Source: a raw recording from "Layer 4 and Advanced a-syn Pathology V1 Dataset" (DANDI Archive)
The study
Alpha-synuclein preformed fibrils (PFFs), which seed Lewy-like aggregates, were injected into mouse primary visual cortex (V1), and neuronal calcium was imaged there in vivo: in layer 4 at 3-6 months after injection, and in another mouse line at a later stage of pathology.

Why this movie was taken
It is one of many runs collected to follow V1 activity after injection; nobody chose it for what it shows, so it may be uneventful. It is a spontaneous activity run in live Scnn1a-Cre:GCaMP8s mouse 1085, 5 months after injection; the file does not say whether this mouse got fibrils or was a control. Two-photon imaging of GCaMP8s, a calcium indicator mainly in layer 4 excitatory neurons, brighter when they fire; it does not label aggregates. Left: fluorescence, fixed contrast. Right: same field, dF/F above each pixel's 30th percentile in this clip, 0% (black) to +135% (white); fine speckle is noise, embossed edges are tissue motion. Raw rate 10 Hz, 4 frames averaged, so 0.4 s per frame; 150 frames, 0-59.6 s, an excerpt (raw frames 923-1522 of 3000). Rigidly aligned (largest shift 1 px), smoothed, downsized from 512 to 320 px. Bleaching not corrected. Spatial scale not recorded; the view may be rotated or mirrored. No stimulus times are given.

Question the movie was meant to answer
What spontaneous calcium activity occurs in this field over the minute, where, when, and how is it distributed among cells?

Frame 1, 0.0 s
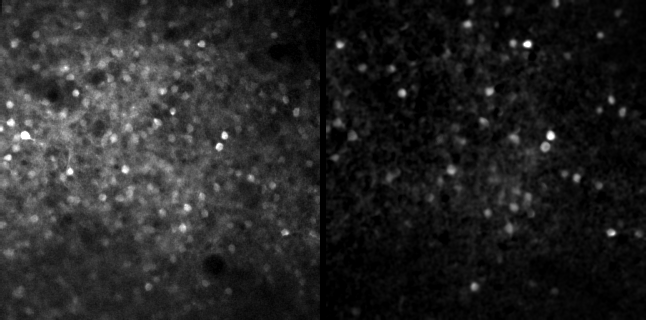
Layer 4 excitatory neurons, the main recipients of visual thalamic input to V1, are firing sparsely as the clip opens. They also excite one another and pass activity on to layer 2/3, while local inhibition normally keeps the fraction active at any moment low. Spikes open voltage-gated calcium channels, and GCaMP8s reports the calcium rise within tens of milliseconds and its decay over several hundred, so each 0.4 s frame sums recent spiking.

The field holds many small, round, densely packed somata in a haze of labelled dendrites and axons, interrupted by dark gaps that are probably blood vessels. Roughly two to three dozen somata stand above their own baseline, scattered among many quiet ones. Two touching or nearly touching neurons are strongly active together, one ring-shaped because the indicator is largely kept out of its nucleus. Fainter, diffuse signal around a group of active cells probably reflects neuropil or out-of-focus cells. The brightest soma in raw fluorescence, which has a visible process, rises only modestly in dF/F, so its brightness mostly reflects high expression or sustained calcium.

The run asks whether such activity stays sparse or becomes synchronous. Aggregates are unlabelled and treatment is unknown, so no firing pattern here can be attributed to alpha-synuclein.

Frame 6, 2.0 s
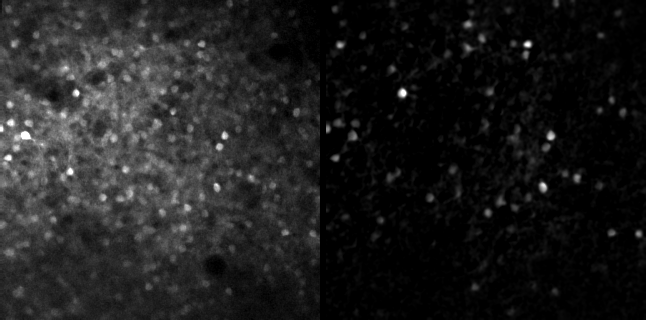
The layer 4 population is passing activity from one set of neurons to another rather than firing together. A soma just below the active pair (in the direction of its ring-shaped member) shows a faint rise at 1.2 s and is strongly active by 1.6 s, a sharp onset that suggests a burst of spikes. A neuron beside the dark, probably vascular, gap also climbs, more gradually, probably because it keeps adding spikes faster than its calcium is cleared.

Meanwhile several cells active at the start fade, and the pair dims but remains visible. Decline over about two seconds is slower than GCaMP8s decay after isolated spikes, so these cells probably tapered off rather than stopping abruptly.

The diffuse signal around the central group also weakens by 2.0 s, consistent with less summed activity in local axons and dendrites, though slight tissue motion could contribute. The neighbours' opposite changes argue against a field-wide synchronous event here.

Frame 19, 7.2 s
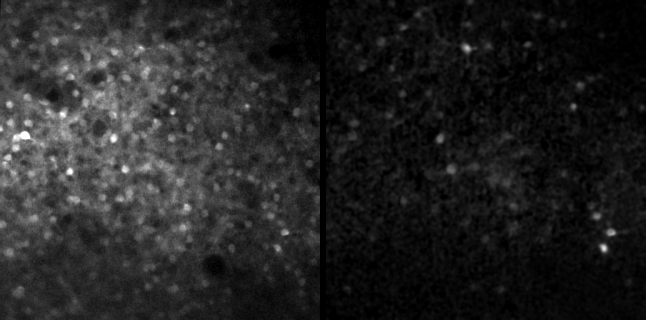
The layer 4 network passes into a lull, losing many neurons almost together, then recruits a different small set. The neuron beside the probable vessel and the tight pair of somata farther along the field stay strongly active to about 2.8-3.6 s. Across the field, neurons more than 40% above their own baseline then drop from about 20 at 3.6 s to 8 at 4.4 s. Withdrawal of shared excitatory drive could do this, but the tissue also slips sideways slightly at 4.0-4.4 s, so a small change of focal plane may contribute. The brightest cells go on fading for a further two seconds, so they probably still fire at a falling rate.

Turnover begins before the lull ends: a central neuron rises from 4.8 s and remains active to 7.2 s. Near the field's edge, one soma switches on by 5.6 s and strengthens, a neighbour joins by 6.4 s, and a third, with a thin process, is active at 7.2 s. That third cell was also active at 2.0 s, so some neurons re-enter. Their sequence could reflect local connections or common input.

Diffuse signal returns at 7.2 s, strongest below the central cells, perhaps from neuropil activity, but its field-wide part could be axial motion.

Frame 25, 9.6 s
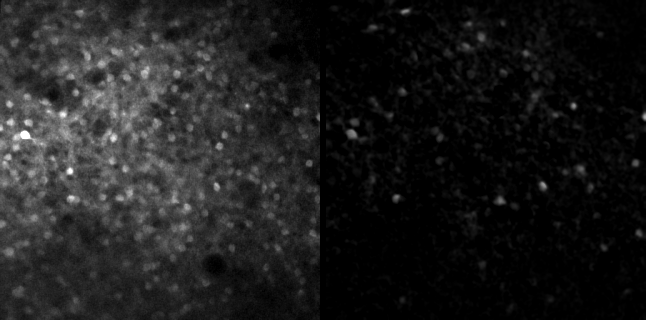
The layer 4 network is replacing one small active set with another, while its diffuse signal swells and then falls. The three neurons near the field's edge stay active together until about 8.0 s, then drop steeply by 8.8 s. Their shared decline suggests common drive ended or local inhibition caught up, though neither input is visible. The central neurons also fade.

New cells join at different times and in separate places. A small, compact soma peaks at 8.4 s and declines over the next second. Another, well away from it, jumps at 9.2 s, probably with a spike burst. The brightest raw soma climbs through 9.6 s, so high expression does not mean it is silent.

Diffuse signal spreads even into cell-poor regions at 8.0 s, then falls to a low by 9.6 s as individual somata remain active. Shared neuropil input could do this, but so could slight axial motion, so it is weak evidence of synchrony.

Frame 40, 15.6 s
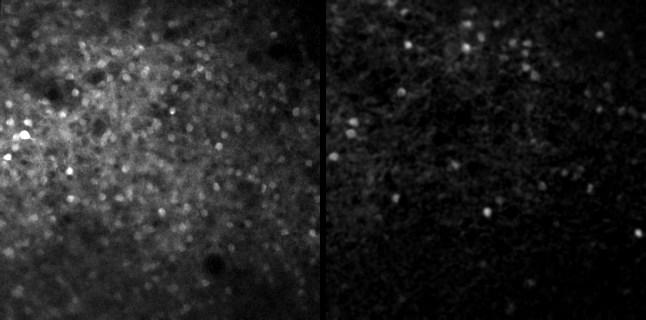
The layer 4 network is still in the lull that began near 4.4 s and then recruits a small, scattered ensemble that fires for seconds rather than in one brief burst. At 10.4 s few somata stand out, but fluorescence has dipped to about 10% below baseline in cells, neuropil and cell-poor areas alike. With that shared dip set aside, about eight neurons are active, as at 8.0 s, so firing has not clearly fallen further. Quieter neuropil, slight axial motion or an optical dip could cause the shared part.

Recovery is staggered. The bright cell's neighbour strengthens by 11.6 s. By 12.8 s two widely separated neurons, one central and one at the field's edge, are strongly active, and both remain so through 14.4 s. GCaMP8s would decay sooner after a single burst, so they probably keep spiking. The edge neuron weakens by 15.6 s, as another soma switches on near one that has been climbing since 12.8 s. Such distances fit common input or independent firing better than a spreading wave.

Diffuse signal at 15.6 s has embossed texture, so tissue motion contributes to its pattern.

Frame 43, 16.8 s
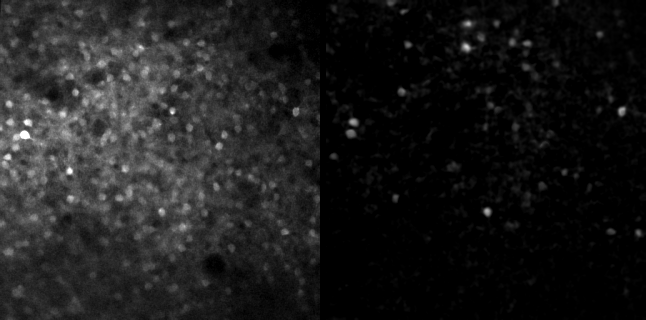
The layer 4 network briefly lifts many scattered neurons together while a small ensemble keeps firing. Between 15.2 and 16.4 s about twenty somata rise, most of them modestly, among them the vessel-side neuron that was active in the opening seconds, and several have partly fallen back by 16.8 s. The strongest recruit, near the field's edge, is barely above baseline at 15.6 s, rises sharply by 16.0 s and stays bright through 16.8 s, so a burst followed by further spikes is likely. Rises this close in time and this far apart suggest shared input, thalamic or cortical, more than local spread.

Individual schedules still differ. The distant edge neuron active since 12.8 s keeps fading as a cell beside it rises weakly. The brightest raw cell and its neighbour hold their signal, as do the central neuron and a soma in the opposite part of the field, probably through repeated spiking.

Diffuse signal falls almost everywhere by 16.8 s, and its embossed texture fades too, so less neuropil activity and settling tissue motion could both contribute. The persistently active somata argue against a network-wide shutdown.

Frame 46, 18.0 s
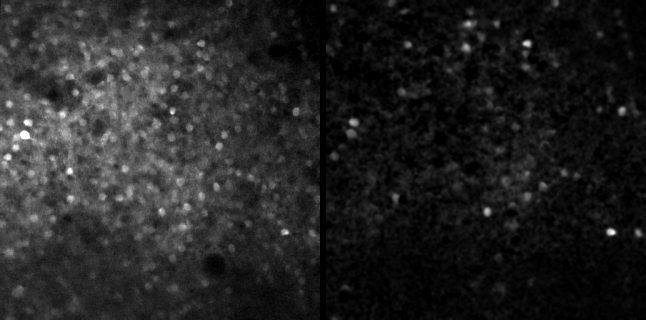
The layer 4 network hands activity to two neurons in separate parts of the field while part of its earlier ensemble winds down. The cell that had been rising weakly beside the fading edge neuron climbs steeply by 17.2 s and strengthens through 18.0 s, so it probably fires a burst and keeps spiking. Its neighbour stays much dimmer, so nearby cells do not simply share one drive. A second, distant soma rises later, by 17.6 s, and is brighter at 18.0 s, as two active cells not far from it lose signal.

The central neuron persists but dims slightly by 18.0 s. The neighbour of the brightest raw cell holds its signal better than that cell does.

Diffuse signal returns, and by 18.0 s is concentrated near several modestly active somata beside the central neuron. Local neuropil activity could explain that patch, but arc-shaped cell edges there show that tissue motion contributes. Staggered onsets still argue against a synchronous event.

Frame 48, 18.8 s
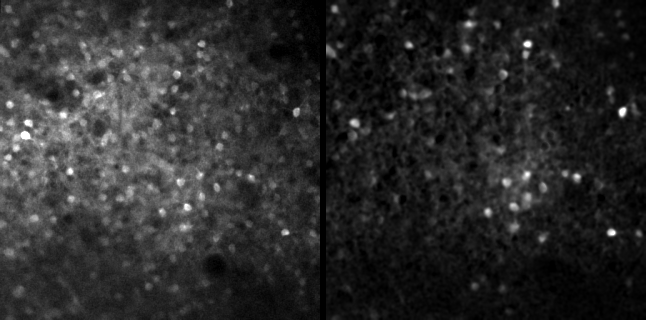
The layer 4 network now recruits a local cluster of neurons nearly together, its most coordinated event so far, as scattered cells also switch on. Beside the central neuron, about five or six somata that were weak or near baseline at 18.0 s climb by 18.4 s. Most hold or strengthen through 18.8 s, so they probably keep spiking. Several also brighten as whole cell bodies in raw fluorescence, which supports real calcium entry and makes the patch at 18.0 s look more like the start of this event than mainly tissue motion. Shared thalamic or cortical input, or recurrent excitation among neighbours, could explain the grouping; 0.4 s frames cannot show who led.

Diffuse signal rises most around the cluster, consistent with active neuropil, and less strongly elsewhere. The central neuron dims slightly and the brightest raw cell fades, while a distant edge neuron strengthens steeply and another soma joins by 18.8 s. In all, around twenty somata rise between 18.0 and 18.8 s, many of them outside the cluster, and active neurons go from about 20 to 31. The event is therefore densest locally but not confined there, although most labelled cells stay quiet.

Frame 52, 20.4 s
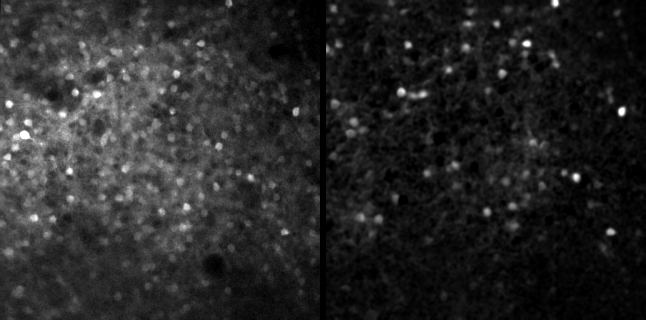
The layer 4 network ends its local cluster event within about a second, but recruitment moves on to scattered cells and the active population keeps growing. Most clustered somata still signal at 19.2 s but fade markedly by 20.0 s, while two at the cluster's margin decline more slowly. The cluster's shared drive was therefore probably brief, ended by waning input or local inhibition.

At 19.2 s two well-separated neurons jump together, so common input or chance is likelier than local spread. One, near the probable vessels, brightens along with a thin process leaving its soma, probably a dendrite in which spikes or synaptic input also raised calcium; the process is lost from view by 20.0 s. Both somata dim by 20.4 s. A neighbour of the vessel-side cell switches on only at 20.0 s, as does a close pair of somata far from it; these hold to 20.4 s.

Two neurons toward one edge stay strongly active. By 20.4 s about 36 neurons are active, against 20 at 18.0 s, spread over most of the field. Such broad, staggered growth fits shared input rising over two seconds; relay neurons of the visual thalamus follow pupil-linked arousal in other mice (PMC8152899), but arousal was not measured here.

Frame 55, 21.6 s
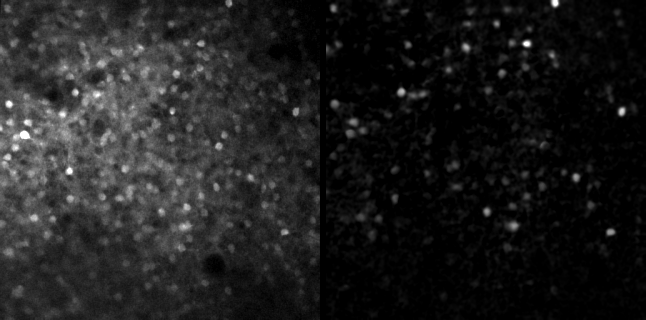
The layer 4 network reaches its most widespread activity so far, then begins to wind down cell by cell. About 39 neurons are active at 20.8 s and about 29 still are at 21.6 s, so this is not yet a lull. The vessel-side neuron that jumped at 19.2 s dims steadily through 21.6 s, while its later-recruited neighbour declines much less and probably keeps spiking. Neurons this close therefore end their activity separately. The close pair of somata that switched on at 20.0 s fades too, as do the remnants of the local cluster.

Recruitment does not stop. A soma at the cluster's margin strengthens by 20.8 s and stays active, and a cell at the far edge climbs by 21.2 s. Another, bright in raw fluorescence, rises only weakly from 20.8 s. Three neurons toward the field's edges remain strongly active, probably through sustained firing.

Diffuse signal drops by about 10% across the field, most sharply by 21.6 s, and makes the active cells look fewer than they are. Quieter neuropil fits the fading somata, but slight axial motion could contribute to so uniform a fall.

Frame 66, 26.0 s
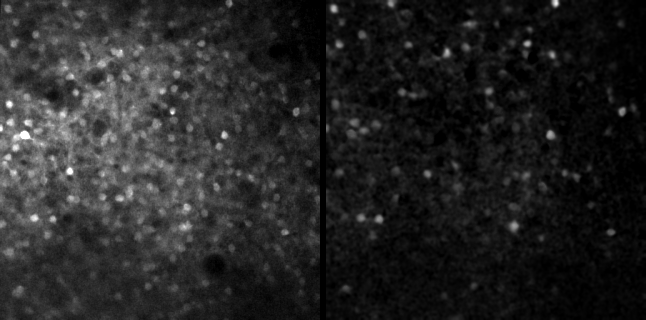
The layer 4 network stays moderately active, with about 22-27 neurons above baseline, well above its earlier lull, and refills its active set a few neurons at a time. The strongest recruit is the solid member of the touching pair that was active at the start. It is weak at 22.4 s, bright across its whole soma by 23.2 s and only slowly dimmer at 26.0 s, which suggests a burst followed by continued spiking. Its ring-shaped partner, which fired with it at 0 s, stays near baseline this time, so the two share drive on some occasions and not others.

Elsewhere, one neuron is active by 22.4 s and a near neighbour joins by 23.2 s, strengthening through 25.2 s as both persist. A central cell rises only gradually and stands out at 26.0 s.

Other neurons re-fire. An edge cell that dims after 21.6 s is strong again at 24.0 s, then decays over about two seconds, and another edge cell fades and recovers by 26.0 s. Repeated episodes fit intermittent bursting, driven by renewed input or local recurrence.

Diffuse signal drops sharply at 25.2 s and returns by 26.0 s while active somata persist, so axial motion or an optical dip probably contributes more than neuropil silence.

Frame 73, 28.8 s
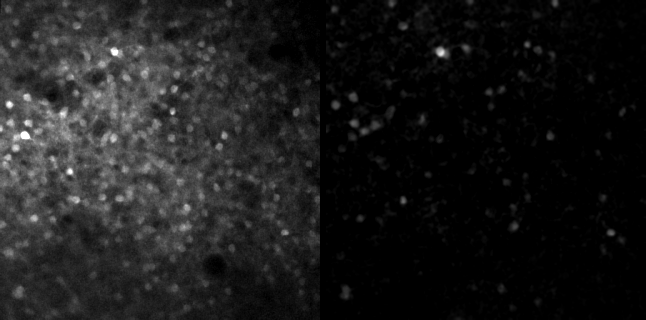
The layer 4 network falls back into a lull in which many neurons drop together, but one fires strongly against it. Active neurons fall from about 23 at 26.8 s to 12 at 27.6 s. Loss of shared drive could do this, but the tissue slips sideways slightly at 27.6 s and the fine pattern between cells changes with it, so a shift of focal plane may contribute. Between 27.2 and 28.0 s a soma touching a previously active cell rises sharply, brightening in raw fluorescence too. It stays bright through 28.8 s while that neighbour is now dimmer, so it probably fired a burst and kept spiking, perhaps on its own synaptic input.

Before this, one neuron flashes at 26.4 s and fades over about a second, as after a short burst. Diffuse signal gathers around a local group of cells from 26.8 to 27.2 s as one soma there brightens, then both fade by 28.0 s, perhaps a weak, brief local event. An edge neuron that rises at 27.2 s outlasts it.

The strong recruit of 23.2 s and the gradual central cell wind down. At 28.8 s the background falls even where somata are few, so axial or optical change probably contributes, yet several edge-side neurons hold or rise, arguing against full network silence.

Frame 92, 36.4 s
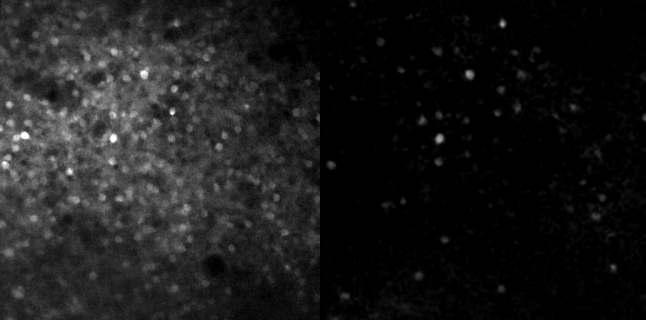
The layer 4 network stays at low activity, with a few neurons ramping or re-firing, until several separated cells rise almost together at 35.2 s. The neuron that fired strongly at 28.0 s falls to about a third of its peak by 31.6 s, climbs again to a second peak at 32.8-33.6 s and is near baseline by 36.4 s, so it probably fired two bouts rather than one long taper. A central neuron, faint at 28.8 s, climbs through 32.4 s, dips by 34.4 s and jumps at 35.2 s to remain strong at 36.4 s. A second neuron climbs more gradually from 32.8 s, and a third, far from both, switches on between 34.4 and 35.2 s. Shared input could explain the common step, though a small shift of focal plane may add to it.

Other activity is briefer. Two neurons in a distant part of the field are active together at 32.8 s, in raw fluorescence too, but gone by 34.0 s, perhaps reflecting shared input. The edge-side group fades by 35.2 s, while several weak somata beside the central neuron appear by 36.4 s, a possible small local recruitment.

Diffuse signal swells at 32.8 s and falls by 34.0 s, even between cells. Neuropil could contribute, but axial or optical change is also plausible.

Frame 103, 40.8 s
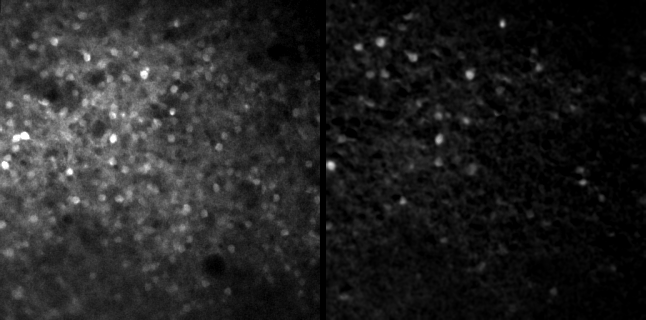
The layer 4 network builds up a loose local group of neurons, one after another, around a few cells that keep firing. Near the field's edge, a soma at baseline at 36.4 s appears weakly at 37.2 s, peaks by 38.0 s and declines slowly from about 39 s through 40.8 s, so a burst followed by tapering spikes is likely. Its neighbour climbs more gradually and overtakes it by 40.8 s. A close pair strengthens to about 39.2 s, and another nearby soma, faint at 39.2 s, is strong at 40.8 s, in raw fluorescence too. Such staggering over three seconds suggests recurrent excitation or slowly varying common input rather than one synchronous volley.

The central neuron and a second persistent cell stay bright, probably through continued spiking, and the weak somata near the central neuron linger, supporting a small local recruitment.

In a distant region, diffuse signal and several weak somata rise at 38.4 s and mostly fade by 40.0 s, possibly a brief neuropil event. At 40.8 s sideways tissue motion embosses the whole field, but the field is also about 10% brighter than at 40.0 s, which sideways motion alone would not produce; neuropil activity or an axial shift is likelier for that part.

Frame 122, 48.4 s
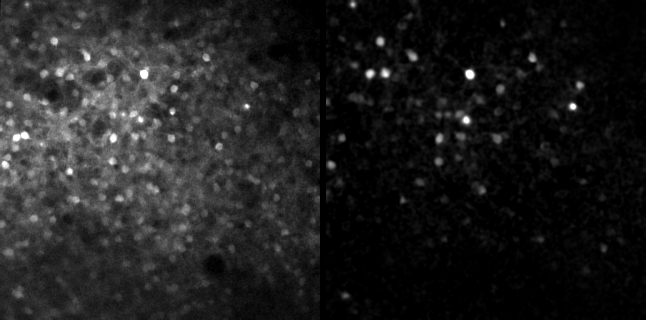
The layer 4 network adds several separated neurons in a single step, then keeps this core firing while others join, leave or re-fire. Directly beside the central neuron, a soma that was weak at 40.8 s is intensely active by 41.2 s, holds to about 44.8 s and fades by 47.2 s. At least three other neurons, scattered across the field, jump in the same 0.4 s, in raw fluorescence too. Shared input could explain this, perhaps linked to animal movement, because the tissue jerks sideways at 40.8-41.6 s. A focal shift may add to it, but somata change relatively little over a few micrometres (PMC7318612), so the strongest rises probably include spiking. The central neuron barely changes, so the two neighbours do not share all their drive.

Within the edge group, two adjacent neurons strengthen gradually and almost in parallel through 48.4 s, perhaps from shared input. Another there dips at 44.8 s, recovers by 46.0 s and weakens again, suggesting renewed bursting. A far-off soma that had faded after the 41.2 s step strengthens again from 46.0 s beside an already active neighbour.

By 48.4 s a longtime active neuron and one near the central cells both surge, perhaps by common input or chance. Weak somata alongside the latter suggest limited local recruitment, but most of the population stays quiet.

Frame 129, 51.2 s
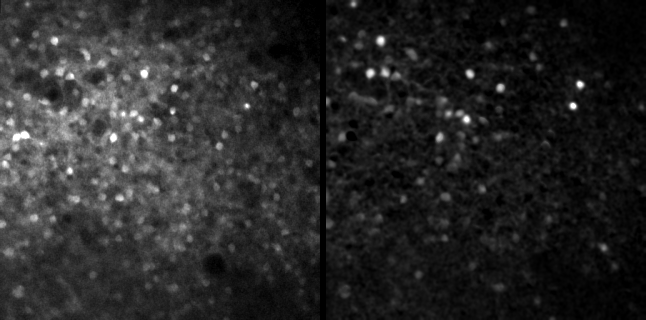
The layer 4 network keeps its core of firing neurons while one strong recruit and a small local group come and go. One soma, weak at 48.4 s, jumps by 49.2 s in dF/F and raw fluorescence alike, holds to about 50.4 s and dims by 51.2 s: probably a spike burst, some continued spiking, then decay. In the same step a distant neuron near the field's edge strengthens beside an already active neighbour, but stays bright, so any shared trigger did not set how long each fired.

Around the central neurons, several weak somata rise together from 48.8 to 49.6 s, and most fade by 51.2 s, which supports limited recruitment by local excitation or common input. The longtime active neuron that surged at 48.4 s declines slowly, probably as its spiking tapers. Beside the active edge pair, another soma emerges from 50.4 s.

At 51.2 s elongated outlines appear abruptly across the field, so motion probably dominates that texture rather than dendritic calcium. The field as a whole is also slightly brighter, in cell-poor areas too, which sideways motion would not cause; neuropil activity or an axial shift could.

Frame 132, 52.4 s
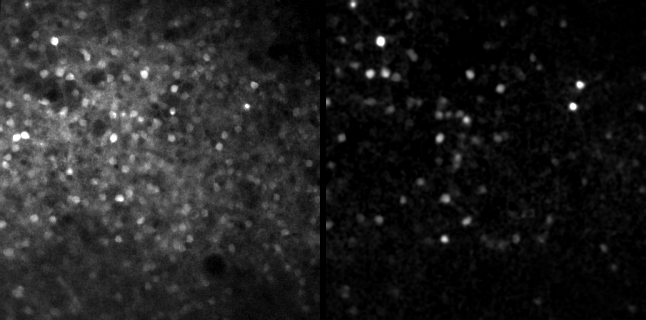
The layer 4 network recruits a second set of neurons almost together, in a part of the field away from the persistent edge group. Between 51.6 and 52.0 s, at least three somata there rise in the same step. One was already moderately active and two were lower, and the strongest also brighten in raw fluorescence. A looser row of weak somata beside them rises too, as does one cell next to the central neurons. All remain visible at 52.4 s: two are slightly dimmer while one is brighter still, so the cells differ in how long they keep spiking after the shared onset. Shared input or fast recurrent excitation could explain the grouping; 0.4 s frames cannot show which neuron led.

The edge pair, the bright cell near them and the distant pair stay strongly active through this, so the new drive neither resets nor recruits the whole layer. The elongated outlines of 51.2 s clear by 52.0 s while somata persist, which supports motion as the cause of that texture, whereas overall brightness declines more gradually.

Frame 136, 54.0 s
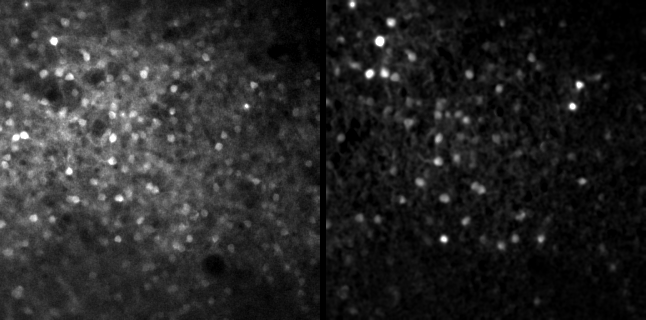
The layer 4 network climbs to its second broad peak of activity, from about 28 active neurons at 52.8 s to 35 at 54.0 s, by adding cells in quick succession to its persistent core. Directly beside the central neuron, the soma that fired strongly from 41.2 to about 45 s is near baseline at 52.8 s, switches on again by 53.2 s and strengthens through 54.0 s, in raw fluorescence too, so it probably fires a burst followed by further spikes. A distant soma emerges over the same interval, and a touching pair climbs from 53.2 s to become distinct by 54.0 s, perhaps through shared input or local excitation. Near the bright edge pair, another neuron appears at 53.6 s and is strong at 54.0 s.

Meanwhile a cell at the end of the short row beside the central neuron fades, as do two others farther away, gradually enough to suggest tapering spiking. The central neuron hardly changes as its neighbour rises, again showing partly independent control.

The grainy haze from 53.2 s has embossed edges, so motion shapes its texture, but the field is also brighter overall, which neuropil or an axial shift explains better. Staggered somatic onsets argue against one synchronous volley, not against shared drive.

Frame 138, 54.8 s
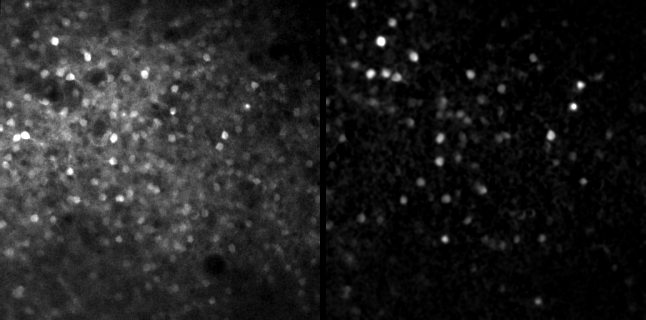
The layer 4 network adds a few strong, separate recruits while its weaker participants wind down. The strongest is again the solid member of the touching pair that was active at the start and again from 23.2 s: near baseline at 54.0 s, it appears at 54.4 s and is intensely active by 54.8 s, brightening in raw fluorescence too, so it probably fires a spike burst. Its ring-shaped partner stays near its own baseline, as it did in the second episode but not the first, so proximity alone does not recruit it and the pair's shared drive comes and goes.

Near the edge group, a weakly active soma strengthens by 54.8 s, its neighbour in the short bright row strengthens modestly, and a remote soma also rises. Such separated onsets fit common input or chance better than local spread.

The central neuron and the soma beside it hold, probably through continued spiking. One member of the touching pair that rose at 54.0 s fades well ahead of the other, which weakens the case that shared drive controls both. Several weak somata nearby and farther along dim together as haze falls; reduced drive could contribute, but crescent-shaped cell edges at 54.8 s indicate motion as well.

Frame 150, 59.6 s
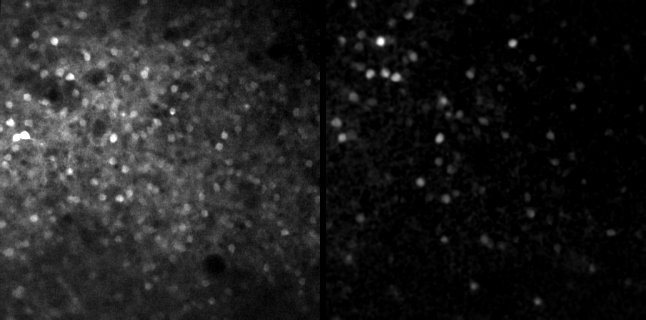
The layer 4 network ends the clip still replacing its active set, with several neurons declining together and one regional event. The neuron that burst at 54.8 s stays strong through 56.4 s and then fades over about two seconds, so its spiking probably tapered off. A distant pair near it dims earlier, and several members of the edge group also step down between 55.6 and 56.8 s before partly recovering, so some drive across these regions may have waned at once.

Near the dark, round, probably vascular gap, a soma emerges by 56.8 s, peaks around 58.0 s and fades by 59.6 s, as a few cells around it rise weakly. Diffuse signal swells here by roughly 20% over the same interval and hardly at all in the opposite part of the field. Because it is regional and the tissue is almost still sideways, active neuropil is its likeliest source, although axial motion is not excluded.

Toward one edge, a pair of close neurons rises by 58.0 s and persists, while a distant soma is strong only at 59.6 s. The brightest edge cell and the central neuron keep firing. Over this minute most cells stay quiet at any instant, yet the number active rises and falls several-fold together, with small local groups inside those swings and no single field-wide volley.

